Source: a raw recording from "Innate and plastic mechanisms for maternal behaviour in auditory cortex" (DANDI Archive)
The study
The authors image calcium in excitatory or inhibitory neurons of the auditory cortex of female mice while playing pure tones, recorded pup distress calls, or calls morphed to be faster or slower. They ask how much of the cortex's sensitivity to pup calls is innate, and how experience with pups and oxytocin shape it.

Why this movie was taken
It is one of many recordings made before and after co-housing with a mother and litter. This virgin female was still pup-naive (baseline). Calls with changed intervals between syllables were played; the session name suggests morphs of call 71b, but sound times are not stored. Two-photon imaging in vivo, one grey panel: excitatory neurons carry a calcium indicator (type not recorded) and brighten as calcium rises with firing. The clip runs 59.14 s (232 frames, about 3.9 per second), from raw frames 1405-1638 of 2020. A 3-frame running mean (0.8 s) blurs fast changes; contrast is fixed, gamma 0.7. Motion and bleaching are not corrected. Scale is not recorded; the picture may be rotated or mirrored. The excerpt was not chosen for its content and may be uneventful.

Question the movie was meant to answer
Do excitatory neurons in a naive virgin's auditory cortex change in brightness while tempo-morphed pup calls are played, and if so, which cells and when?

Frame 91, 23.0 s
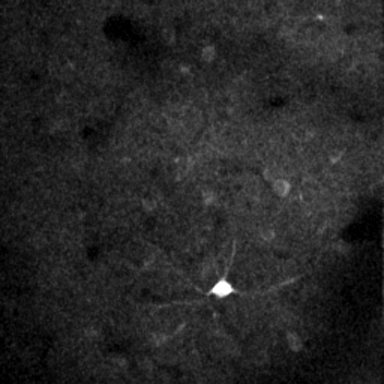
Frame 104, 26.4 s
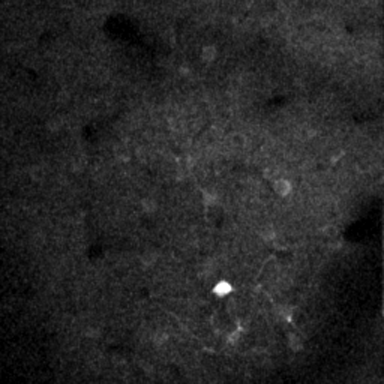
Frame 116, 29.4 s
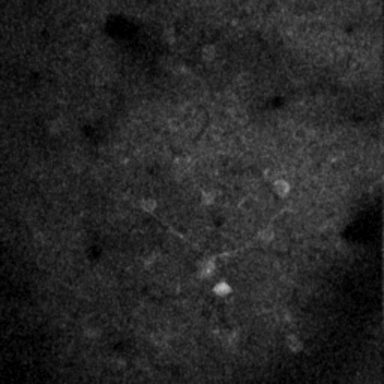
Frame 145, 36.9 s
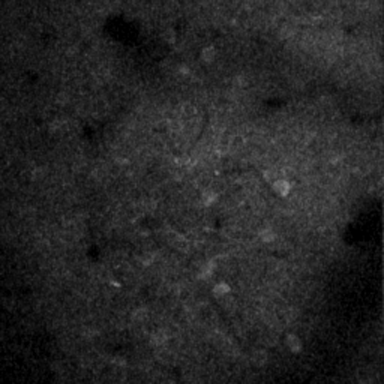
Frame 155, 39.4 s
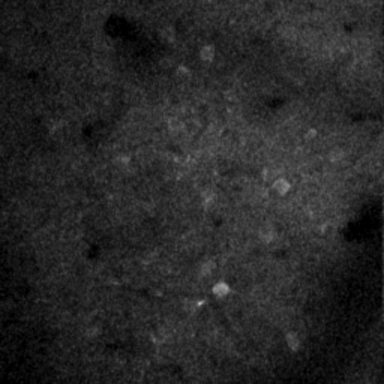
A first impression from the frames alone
The bright neuron's calcium rises may fall on a grid of about 4.1 s with skipped beats. Seen: from 23 s its rises and bursts come at about 23.0, 30.7, 38.9 (small step), 43.3, 47.6 and 51.3 s. The notes stress the last three, about 4 s apart. The earlier gaps (7.7 and 8.2 s) are close to two such intervals, so all six lie within about 0.5 s of a grid with beats missing near 27, 35 and 55 s. The modest rise near 16-17 s does not fit, and the 38.9 s step may be partly refocusing. Inference: a repeated stimulus with response failures or an intrinsic slow burst rhythm could do this. A post hoc fit to few events could also arise by chance.

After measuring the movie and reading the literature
Active neuron's bursts show no lasting 4-second beat
One very active nerve cell in a mouse's hearing cortex lit up every 1.5 to 13 seconds, and the four-second beat seen in six chosen flashes did not hold over the whole clip or in two other recordings of apparently the same cell.

What cannot be tested comes first: there are no sound times or silent trials, and only 232 of 2020 frames. Why the cell bursts is therefore unknown.

The bright excitatory neuron repeatedly fills with calcium, and at stronger events its dendrites light too, as expected for genuine bursts. All six of six named rises are there, although the one at 39.3 s falls during a sideways shift and overall dimming. Alone they lie within 0.32 s of a 4.04 s grid, with p about 0.003-0.01 near 4 s and 0.03-0.04 over 2.5-9 s. Even allowing a search over windows in three clips, irregular firing matches this in only 3.3% of simulations. The run is thus somewhat unusual.

It does not extend. A visible step at 37.3 s breaks the grid, and nine onsets across the clip fit no better than chance by deviation (p 0.62-0.68), though phase locking alone gives 0.057-0.09. The soma is often clipped; an unclipped ring shows a hidden burst near 9 s and onsets about 2-3 s apart in the first 20 s.

The decisive comparison is the same mouse. With the bright soma masked, fields match at correlation 0.93 (rec_15981122) and 0.77 (rec_15981123), against 0.01-0.13 for other mice, so this is apparently the same neuron. Neither shows 4.1 s timing (p 0.13-0.84). In rec_15981122 there is a near-fit at 4.34 s, p 0.05 uncorrected and 0.21 over wider periods. Pooled, 7 of 33 intervals lie near multiples of 4.1 s, 6.2 expected; automatic lists give 7 of 26 and 4 of 26, about 5 expected. The test detects a planted grid in at least 97% of runs with half the intervals on it and jitter up to 0.3 s. Against this reading, main-clip onsets folded at 16 frames give p 0.03 uncorrected, from the data that suggested the period.

Nor do other cells share a 16-frame beat: 0 of 6 movies exceed z 2. Planted responses in 20% of sites were always detected, but in 10% only 50-75% of the time, so a very sparse response is not excluded.

Averaging and clipping blur or hide bursts; excerpting can make a short run look regular. A few very active neurons among quiet ones is known from rat auditory cortex (PMC2214813). The source paper was unreadable. I conclude that this one neuron's bursts are real, that a lasting 4.1 s beat is not supported in three of three clips, and that brief loose pacing remains a small possibility.

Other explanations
Common stimulus every 4.1 s with failed trials (about 7%). For: sounds were played; lengths 420, 820, 1220 and 2020 equal 20 + 400k, so 400-frame blocks, divisible by 16, are plausible (inference); main-clip population z at 16 frames is 1.5-1.7. Against: 16-frame z is 1.5, 0.4, -0.6, -1.3, -0.9, -0.3 in six movies. Planted responses on half the beats gave z above 2 in 1.00 of runs with 20% of sites, but only 0.50-0.75 with 10% (three NV57 movies), so a very sparse response, such as this one cell, would be missed. No 20- or 40-frame phase in 3 of 3 clips of the neuron (p 0.42-0.97). Irregular or other sound schedules are untested.
Brief or loose intrinsic pacing near 4 s (about 8%). For: late window here, near-fit in rec_15981122. Against: no pooled excess, rec_15981123 has no comparable window (0.66 and 0.92 s), and onsets 2-3 s apart in the first 20 s.
Motion or focus. Could supply the 37-40 s steps. The main bursts show dendrites lighting with the soma (23.0, 47.4 s) and shifts of about 0.5 px or less.
Display and averaging. Clipping hides re-bursts; the 0.8 s running mean blurs onsets by about a frame or two and merges close bursts, but cannot by itself space events 4 s apart. Excerpting and the choice of start at 23 s can make a short run look periodic. Single-plane imaging adds no projection.

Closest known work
Nearest opened: PMC2214813 (passages): awake rat auditory cortex; log-normal firing rates, about 16% of neurons give half of spontaneous spikes. Same: a few very active cells among quiet ones. Differs: electrical recording in rats, no test of slow rhythm in the passages read. Nothing is left as new beyond an unproven brief pacing.
PMC7459331 (opened, passages): two-photon imaging in mouse A1; about 5% of layer 2/3 cells burst to a trained sound. Same: sparse bursting cells. Differs: sound-locked after training; here a naive animal and no sound times.
PMC4908144 (opened, passages): slow rhythmic bursting in layer 6b cells of juvenile mouse cortical slices. Same: slow bursts. Differs: non-pyramidal cells, slice, rhythmic; the rhythm is not supported here.
PMC8387235 (opened, passages): related study of co-housed virgins; pup-call responses by units and photometry, not this neuron's timing.

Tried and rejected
Strict unsaturated-edge mask (correlation >0.8) gave no pixels, replaced by looser masks. Population folding gave no common period across movies; single-movie maxima lay elsewhere, up to z 4.4 at 66 frames in rec_15980636 and 3.5 at 58 frames in rec_15980958, unadjusted for 72 periods. A 10.24 s trial clock was considered because a neighbour lit near 9, 19 and 29 s, but folding the bright neuron at 40 frames gave p 0.58-0.77. Autocorrelation peaks elsewhere: 10.5 s at 0.16 in rec_15981122, 6.7-6.9 s at 0.16-0.25 in rec_15981123, not pursued. Small-cell traces were noisy and near-soma ones carried the bright cell's signal. The onset list in a check merges soma and ring events by hand, so it was repeated on automatic lists in a check. A one-clip window null in a check (0.7% at 0.32 s) is replaced by the three-clip null.

